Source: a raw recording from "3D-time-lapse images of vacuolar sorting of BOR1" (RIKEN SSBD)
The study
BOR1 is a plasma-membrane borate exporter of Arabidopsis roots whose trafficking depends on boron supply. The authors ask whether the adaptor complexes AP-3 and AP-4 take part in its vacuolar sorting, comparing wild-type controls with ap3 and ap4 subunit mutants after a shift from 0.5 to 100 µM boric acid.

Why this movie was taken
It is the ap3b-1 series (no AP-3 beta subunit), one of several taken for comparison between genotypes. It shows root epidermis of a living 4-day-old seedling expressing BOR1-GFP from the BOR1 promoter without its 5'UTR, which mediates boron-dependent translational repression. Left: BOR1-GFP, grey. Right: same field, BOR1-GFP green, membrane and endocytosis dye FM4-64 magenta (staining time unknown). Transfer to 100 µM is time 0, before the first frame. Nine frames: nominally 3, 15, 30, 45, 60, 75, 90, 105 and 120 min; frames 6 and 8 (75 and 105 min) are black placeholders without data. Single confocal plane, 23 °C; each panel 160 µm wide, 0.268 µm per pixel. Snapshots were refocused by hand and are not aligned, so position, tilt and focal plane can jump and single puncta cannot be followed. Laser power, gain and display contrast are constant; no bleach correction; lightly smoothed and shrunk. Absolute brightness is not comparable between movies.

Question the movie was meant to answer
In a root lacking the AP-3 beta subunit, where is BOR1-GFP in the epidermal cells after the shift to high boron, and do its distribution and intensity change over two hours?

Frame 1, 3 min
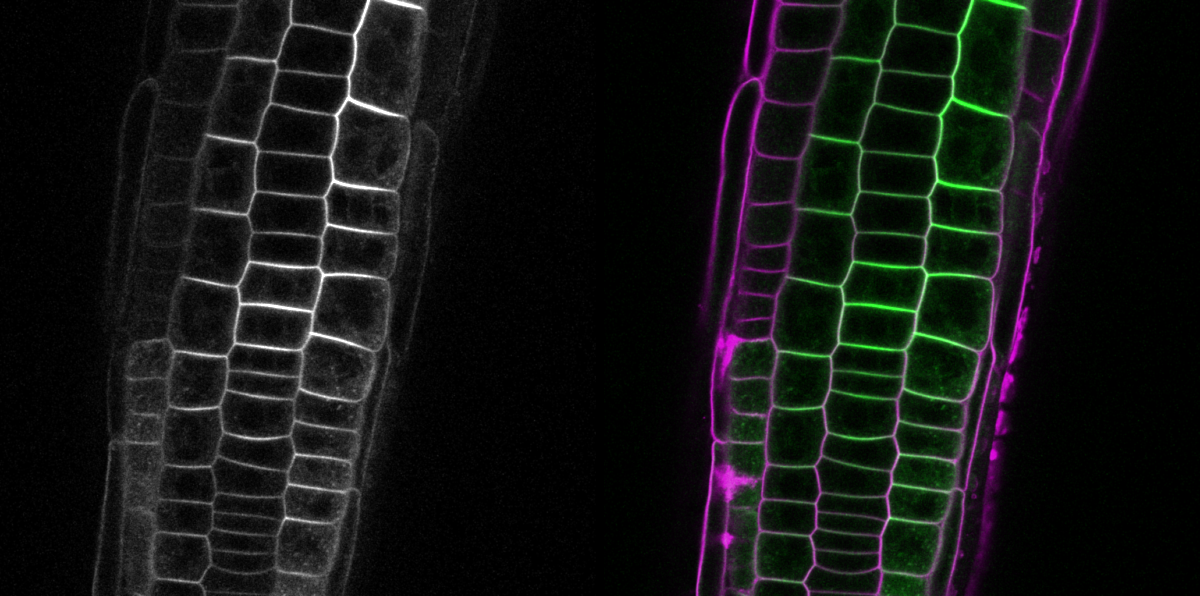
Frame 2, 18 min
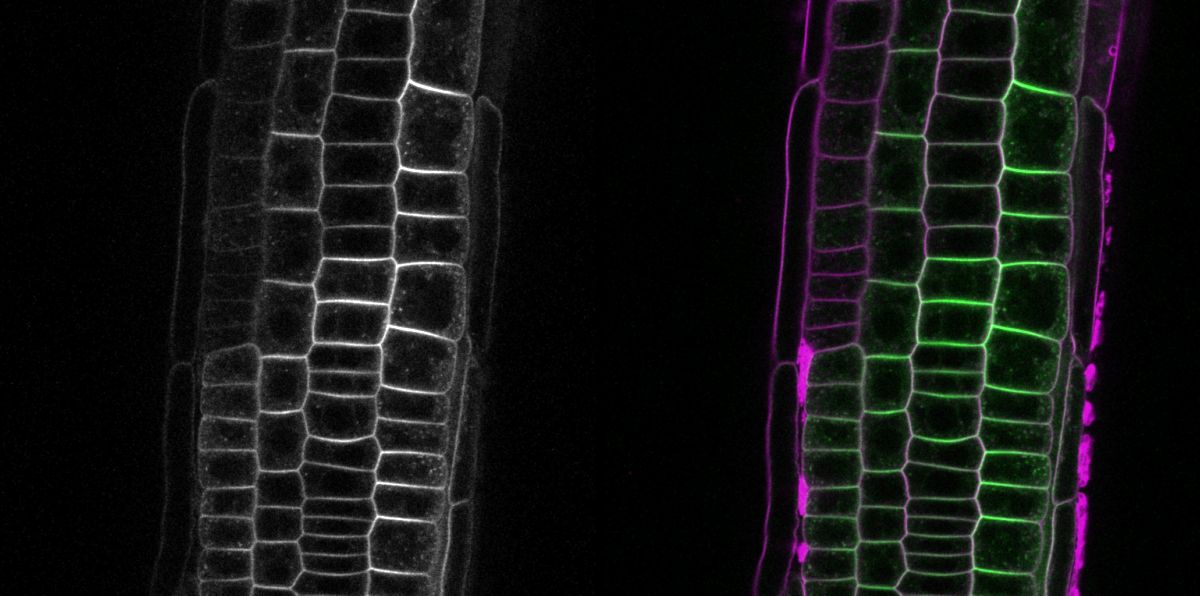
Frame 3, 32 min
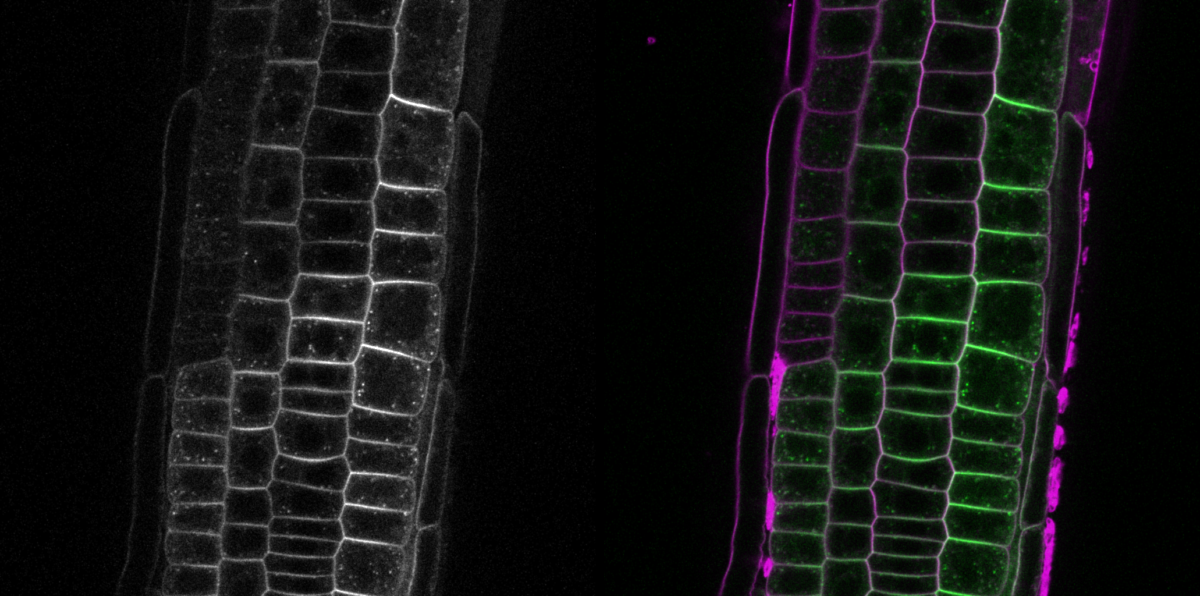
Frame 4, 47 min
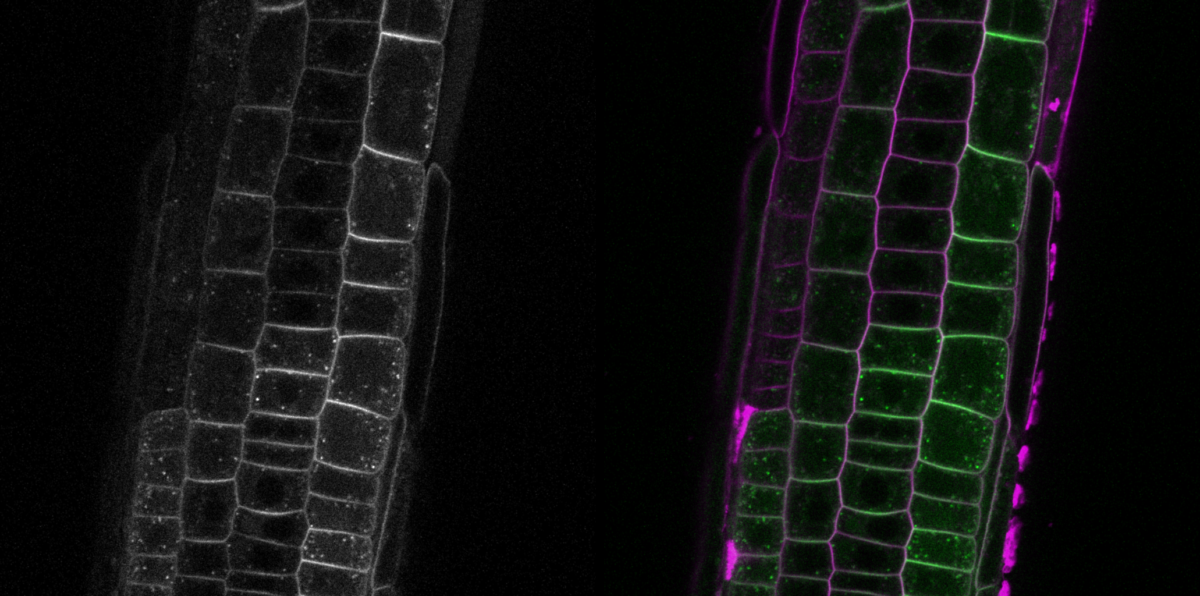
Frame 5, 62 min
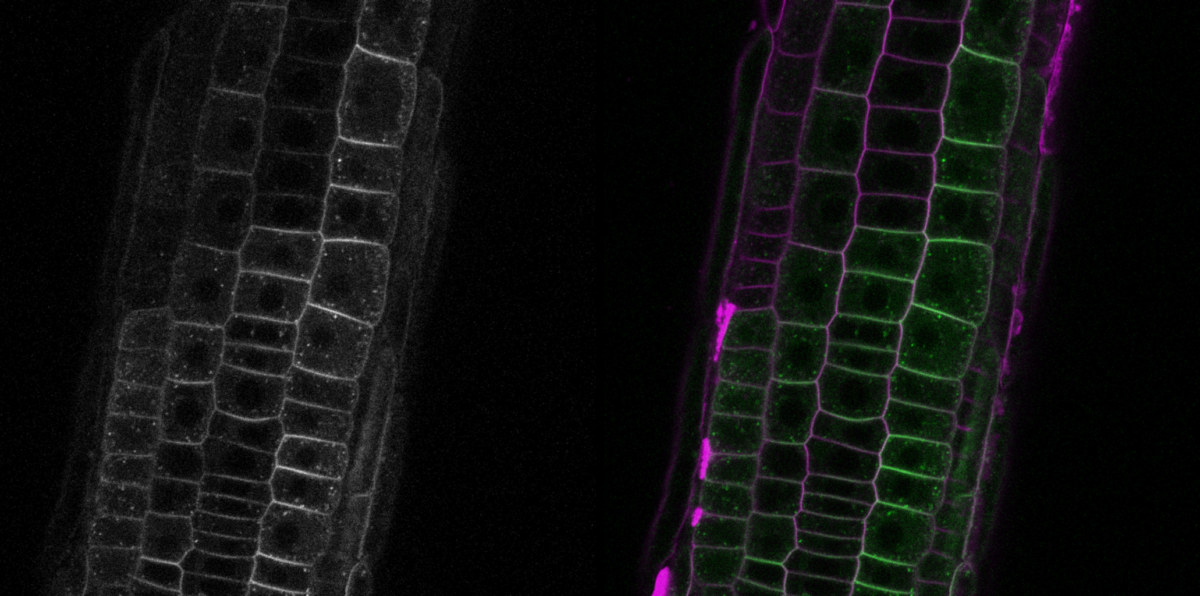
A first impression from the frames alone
BOR1 leaves the plasma membrane at different speeds in groups of cells, with a sharp step inside one file. Seen: the upper central cells carry clear BOR1 on their transverse membranes at 3 min. By 32 to 47 min FM4-64 dominates these membranes, while cells a few positions lower in the same file and cells in the neighbouring file keep strong BOR1. Per the earlier notes, the upper central cells keep about half of their 3 min level at 32 min and about a fifth at 47 min; upper cells of the bright file keep about three-quarters, then half. FM4-64 remains strong across the step, so focus loss alone is unlikely. Inference: clearance may depend on the starting BOR1 load (for example, a saturable or thresholded ubiquitination step), on cell age, on hair or non-hair fate, or on sister groups sharing a state. A uniform bleaching rate does not easily explain it.

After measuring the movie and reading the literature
Neighbouring root cells shed BOR1 at different speeds
After extra boron is given to one mutant root, six cross-walls of older cells in one file lose the boron exporter nearly twice as fast as the eight walls below them, but how sharp the change is and what causes it remain unsettled, and differences along the file also occur in a normal root.

What cannot be tested comes first: there is one root per genotype, one plane, no unshifted control, and no lineage, fate or synthesis marker. The cause is therefore open.

When boron becomes plentiful, root cells ubiquitinate the exporter BOR1, internalise it and destroy it in the vacuole. In this ap3b-1 root the cells of one file do not do so at one pace. I matched each cross-wall through the snapshots by FM4-64 and cell spacing and corrected for display gamma and local background. Six of six upper walls keep 0.25-0.37 of their 18-min BOR1 at 47 min; eight of eight below keep 0.48-0.63. Half-times are about 14-20 and 28-43 min. By 120 min both groups are near the floor, so they differ in timing or speed.

Could processing produce this? Clipping affects two walls, and the difference remains without them and after subtracting a dye bleed-through baseline. FM4-64 shows no step at the boundary. Focus across depth is unlikely but not excluded without a z-stack.

The sharpness is less secure. A step beats a linear trend at 47 min (p 0.008) and 62 min (p 0.041), but not at 32 min (p 0.079) or at 62 min after dye normalisation (p 0.106). At 62 min the largest jump is three walls lower, and jumps this large occur in 5 of 6 files. Starting BOR1 rises about threefold at the boundary, which exaggerates it by eye.

Does load set speed? Mostly the evidence says no: load-matched walls differ at 62 min (p 0.004), and position keeps its correlation when load is controlled while load does not. But the matched walls lie far below the boundary, and only two exist at 47 min (p 0.07). Load at the boundary itself is not excluded.

Position explains more. Older cells lose BOR1 faster in 5 of 6 files at 62 min, though in only 3 of 6 at 47 min, and not clearly in the wild-type central file. The wild-type right file also changes abruptly (0.34 to 0.71), but a gradient fits as well and its dye drifts. Loss of AP-3 is not needed for such differences.

I infer a developmental, partly group-specific difference in onset or rate. Delayed onset, fading synthesis and unequal boron arrival remain possible.

The source paper was not found. Published BOR1 time courses pool cells. PIN2 turnover already differs between hair and non-hair files. What is left as new is BOR1 after boron and variation within one file.

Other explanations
1. Starting BOR1 load sets speed (saturable ubiquitination). About 12%. For: load and speed both step at w6; load correlates with 47/18 retention in the central file (rho 0.63). Against: matched-load walls differ at 62/18 (5 upper 0.15-0.22, 6 lower 0.32-0.61, p 0.004); load loses its correlation there (0.16) and is reversed in several other files. Caveat: at 47/18 only 2 matched lower walls exist (0.48, 0.60; p 0.07), and all matched walls (w12-w17) lie well below w6, so load remains possible for the boundary itself.

2. More continued synthesis in lower cells. About 15%. For: the construct lacks the repressive 5'UTR. Against: lower walls fall to 0.05-0.14 by 120 min, so there is no large plateau; fading synthesis is not excluded.

3. Unequal arrival of boron (root cap, depth). About 8%. For: root-cap edges lie beside lower cells; a lag fits. Against: adjacent central cells differ; files change at different heights. Untestable here.

4. Focus, tilt, bleaching, clipping, display. About 10%. For: manual refocusing, one plane, BOR1 polar across depth, 7-24% clipped pixels at w6-w7. Against: FM4-64 without a step at w6, effect in unclipped walls and after baseline subtraction. FM4-64 does drift in the ap3b-1 left and WT right files, so those are weaker.

5. Hair or non-hair fate. May act between files but cannot produce a change inside one file; fate not marked.

6. Loss of AP-3. Not needed, since a wild-type root is heterogeneous too; a contribution cannot be tested with one root each.

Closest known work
Nearest: PMC4513926 (opened): PIN2 has lower plasma-membrane abundance and higher vacuolar turnover in trichoblast than atrichoblast files, with equal FM4-64 uptake. Same: neighbouring epidermal files differ in turnover of a plasma-membrane transporter. Differs: PIN2, no boron response, no change inside one file. What is left as new: BOR1 after boron, and difference along a single file.

PMC8136889 (opened): BOR1-GFP loss from epidermal plasma membrane after a 0.5 to 100 uM shift, mean and SD over 67 WT cells from three roots. Same assay; passages read pool cells and do not analyse position, file or load.

PMC4737877 (opened): boron-dependent degradation of BOR1-GFP-HPT; no cell-group kinetics in the passages read.

PMC7997971 (opened): AP-4 at the TGN; background only.

PMC6892858, PMC3954168: search results only, not opened.

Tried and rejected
- Tests needed but impossible here: unshifted control, z-stack, more roots, lineage or fate marker, synthesis block, boron sensor.
- Frame 1 as sole reference: rejected for uneven FM4-64 change.
- Step test in six files, 12 GFP tests, uncorrected: step preferred in the central file at both times and in the left file at 62/18 (p 0.040, but FM4-64 steps there too, p 0.039); not in the right file or any of 3 WT files. The central file was chosen post hoc.
- Clipping, bleed-through, load matching, partial correlation, wall width and jump counts: group difference survives; uniqueness of the w6 jump does not.
- Two automatic peak-numbering offsets were corrected from cell spacing; one script failed and was rerun.
- WT right distal walls with retention near 1 have loads of 14-21 and are not relied on.

